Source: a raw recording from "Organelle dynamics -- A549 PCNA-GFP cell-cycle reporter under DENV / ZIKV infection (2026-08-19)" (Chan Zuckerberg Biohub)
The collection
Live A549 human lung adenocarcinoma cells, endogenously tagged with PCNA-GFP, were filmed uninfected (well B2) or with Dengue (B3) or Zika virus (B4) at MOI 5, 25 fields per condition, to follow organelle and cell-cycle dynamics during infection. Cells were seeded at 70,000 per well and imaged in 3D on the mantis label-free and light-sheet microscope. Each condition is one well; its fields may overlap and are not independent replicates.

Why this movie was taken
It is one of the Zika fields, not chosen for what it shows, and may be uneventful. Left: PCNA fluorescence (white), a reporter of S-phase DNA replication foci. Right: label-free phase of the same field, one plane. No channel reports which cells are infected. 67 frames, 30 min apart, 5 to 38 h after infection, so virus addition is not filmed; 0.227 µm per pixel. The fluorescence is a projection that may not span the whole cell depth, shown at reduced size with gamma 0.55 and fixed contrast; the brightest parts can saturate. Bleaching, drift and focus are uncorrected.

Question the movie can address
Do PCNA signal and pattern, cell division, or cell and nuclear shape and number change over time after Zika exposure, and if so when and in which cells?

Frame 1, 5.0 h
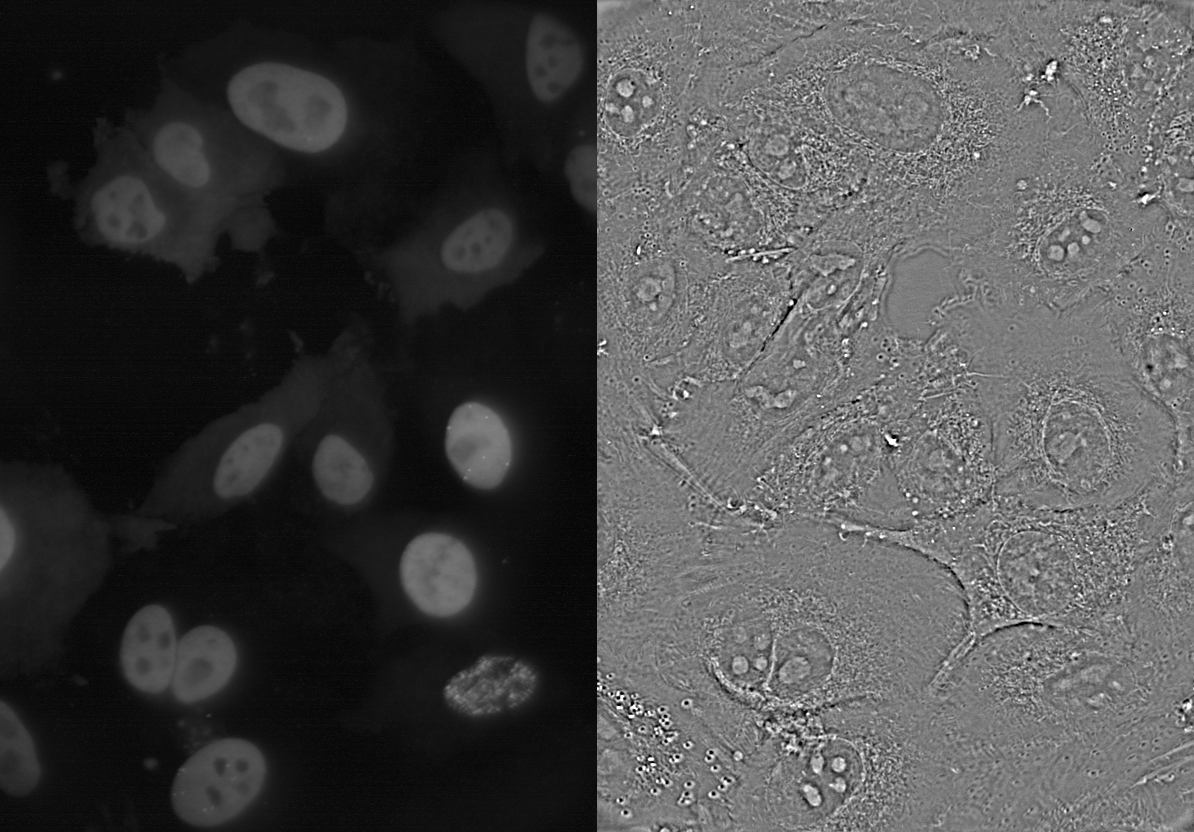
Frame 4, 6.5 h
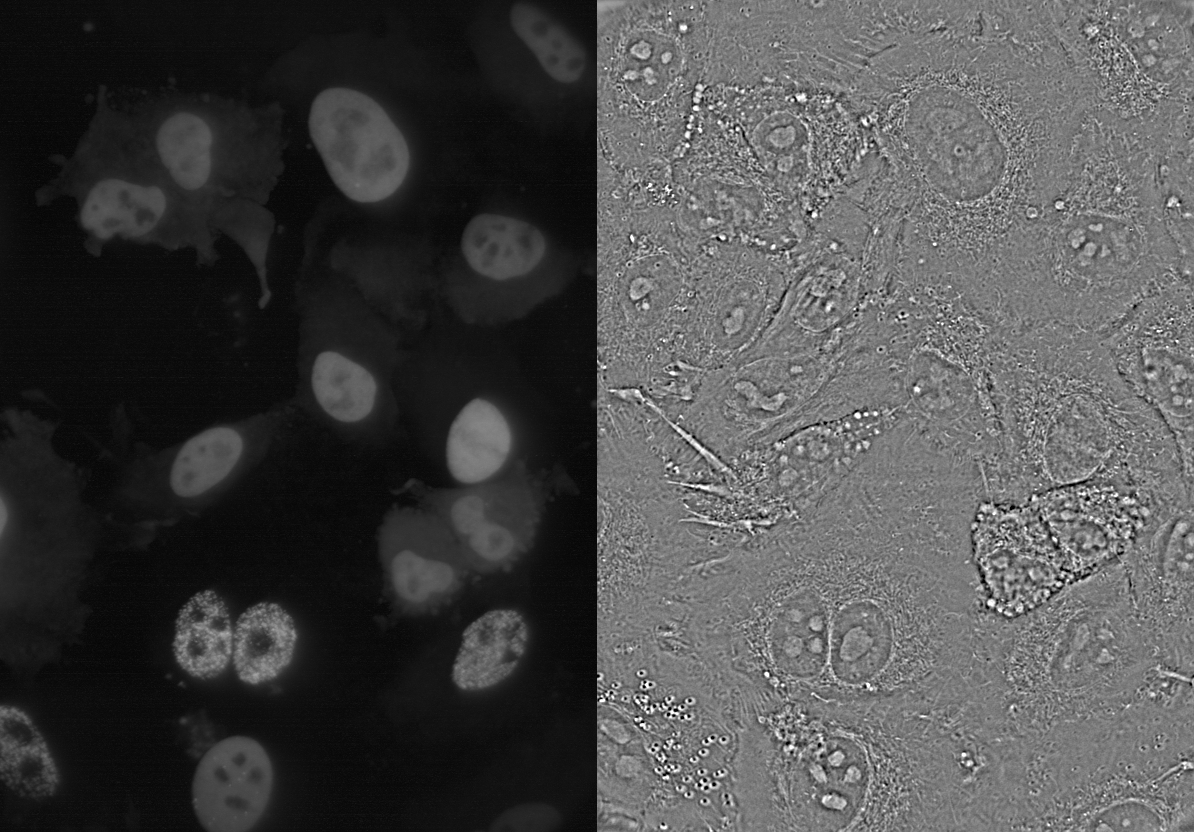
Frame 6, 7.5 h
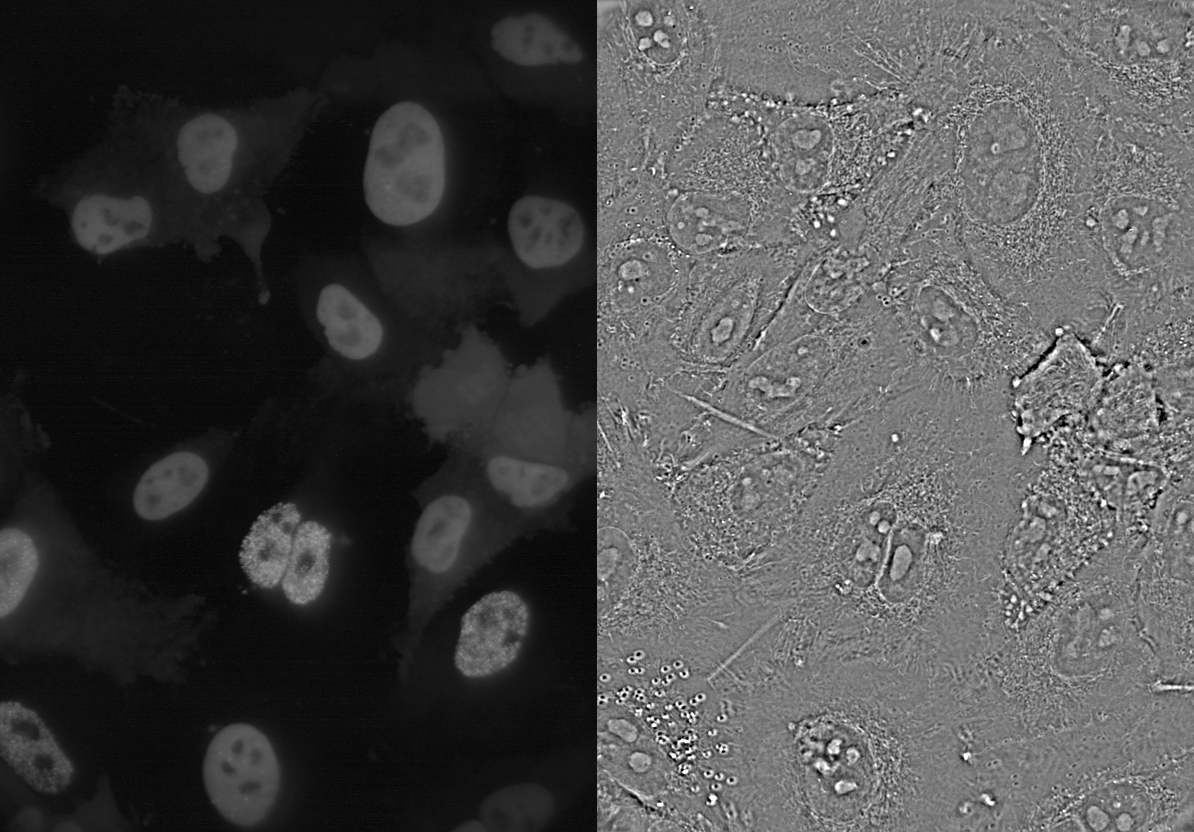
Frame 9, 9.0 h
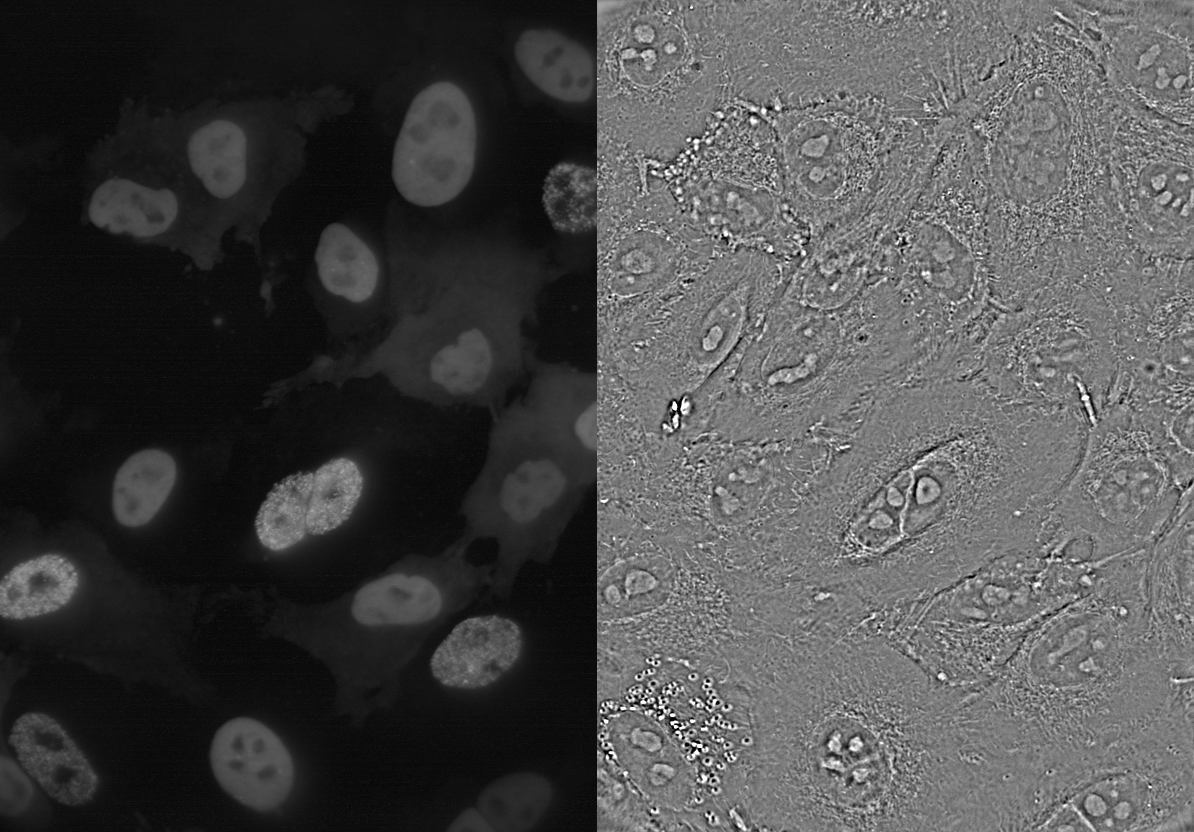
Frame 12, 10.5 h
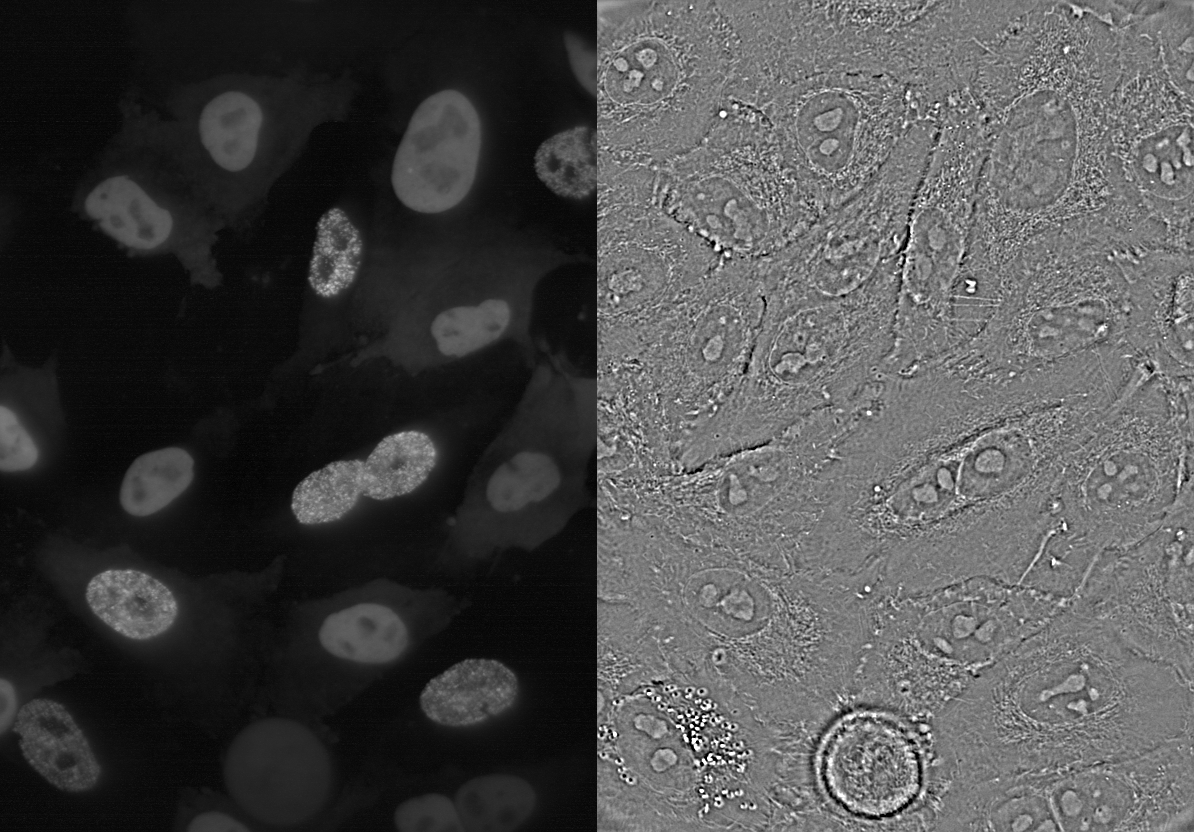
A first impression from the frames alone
Outcome of mitosis worsens around 22 h, and the later mitoses may also last longer. Frames: the early divisions (5.5, 7 and 20 h) go from a round or PCNA-filled cell to daughters in about 30-60 min and give spread daughters, several of which later cycle or survive. The 10 h division is slightly slower, and one daughter later dies. From 22.5 h, envelope breakdown to cleavage or blebbing takes about 1.5 h. Both daughters of the 22.5 h mitosis die, all products of the binucleate mitosis die, the left-edge mitosis yields no clear daughters, and the upper-right pair survives but recovers nuclear PCNA poorly. Cells may therefore enter mitosis after they can no longer exit it safely, with mitotic exit an early point of damage. Inference: Zika has been reported to disturb centrosomes and mitosis in other cells, but ploidy and light dose also matter.

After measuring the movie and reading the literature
Cells dividing late after Zika often fare badly
In one Zika-exposed film, two of three cells that divided after 22 hours lost all their daughters, but division was not reliably slower with time, cells that never divided died too, and a link to the virus itself was not tested.

The first reader proposed that mitosis turns bad around 22 h after Zika exposure, in length and in the fate of daughters. The tests that matter most come first: lengthening with time was not reproduced, and infection, chromosomes and cause cannot be seen here.

Length. Counting frames in which PCNA floods the cell, the main movie gives 1, 1, 3 and 1 for mitoses at 5.5, 7, 10 and 20 h, and 3, 3, 3 at 22.5, 25 and 27 h. The 10 h mitosis is therefore as long as the late ones, one late cell is binucleate, and the contrast gives p=0.11. None of six measured mitoses at 19-29 h in two other Zika fields, and none of five in uninfected fields, reaches three frames. Long mitoses cluster in this field for an unknown reason.

Fate. In this field two of three mitoses after 22 h lose all progeny within about five hours; the third pair survives. I saw no clear daughter death in about 14 uninfected mitoses, with one ambiguous product and short follow-up of the last. The left-edge mitosis leaves the picture. Nondividing cells burst as well, from 28.5 h and at 35 h, and rough phase texture climbs in all three Zika fields but little in controls. Mitotic exit is therefore not shown to be the early point of damage.

PCNA. Among daughters born from about 15 h, 8 of 13 in the Zika well and 0 of 11 uninfected had a nucleus-to-surround ratio below 2.6 about three hours after cleavage. This must be narrowed. One low value is contaminated, siblings are not independent, the cut-off was chosen afterwards, and field 0116 contributes 0 of 3. By mitosis it is 5 of 9 against 0 of 7; with a stricter surround, 5 of 13 daughters against 0 of 11. Some late Zika daughters were normal (7.4, 4.5), and one low one may have recovered by ten hours. The clearest case stayed at 1.5-2.2 for nine hours while one uninfected daughter rose from 2.2 to 6.2. Projection, focus and crowding could lower the ratio in other cases.

Explanation. I favour progressive infection damage shared by dividing and nondividing cells. The virus as cause is inferred: each condition is one well, no channel marks infection, and density differs. Light alone is less likely, since controls tolerate the same stated imaging.

Literature. The nearest work filmed progeny loss after Zika in neural progenitors (PMC5180086); related defects are known elsewhere (PMC9093132, PMC5303270). Nucleoporin loss (PMC7354628) could explain poor import but is untested here. The record has no paper. What is left as new is the A549 setting and a weak PCNA lead.

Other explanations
1. Specific Zika spindle or centrosome effect that lengthens late mitoses and kills progeny (about 15%). For: 3/3 late main mitoses have three filled frames; precedents in print. Against: 0/6 in two other Zika fields; the 10 h mitosis also has three; no chromosome marker.
2. Ploidy or lineage (may contribute to single cells). For: the 25 h cell is binucleate and nuclei are lobed before the 22.5 h mitosis. Against: does not explain nondividing deaths.
3. Light damage as main cause (about 10%). For: blue light prolongs mitosis in print. Against: B2 under the same stated imaging has little death.
4. Well or density difference unrelated to virus (about 15%, not excludable): one well per condition; 0116 and 0068 are more crowded than B2, and 0116 is rough from the start (16.0%).
5. Follow-up and edge bias. Real for the early/late comparison; the two lethal late mitoses nevertheless lose their daughters within about 5 h.
6. Measurement: projection, focus and bright neighbours can lower the PCNA ratio, above all in crowded B4 fields. Not excluded for 0068; less likely for the main daughter followed for 9 h.

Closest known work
NEAREST: PMC5180086 (opened at passages), Souza 2016: live H2B-mCherry imaging of Zika-infected human neural progenitors, 24-72 h, 500 or more mitoses per condition; more abnormal mitoses, multipolar spindles and loss of progeny. Same: death of daughters after division, in live cells. Differs: progenitors, chromosome marker; passages read give no mitotic length versus time and no PCNA. Left as new: A549 cells, and a tentative PCNA re-import lead.
PMC9093132 (opened at passages): Zika drives unscheduled mitotic entry and mitotic catastrophe in progenitors, abnormal nuclei from 12 h; weaker in other lines.
PMC5303270 (opened at passages; a check no match): supernumerary centriolar foci and multipolar spindles with Zika; fixed cells.
PMC7354628 (opened at passages): nucleoporins TPR, Nup153 and Nup98 fall by 24 h of Zika; possible cause of poor import, not studied at mitotic exit in passages read.
PMC10620154 (opened at passages): blue light prolongs mitosis; supports the light rival.

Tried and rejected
Late lengthening as a rule: rejected (0/6 in two other Zika fields; main 10 h mitosis already three frames). Left-edge mitosis as failure: censored. Mitosis as the only route to death: rejected, nondividing cells die. Larger crops of 0068 and 0116: picture limit reached. Cytoplasmic-signal area: did not separate B2 from B4 (B2 0059 rises to 17.8%, 0122 peaks at 18.0%). Area in a check fails where neighbours merge; levels were used. Bleaching as cause: mean signal is steady or rises in B2 and in B4 0116, and falls late in main and 0068.

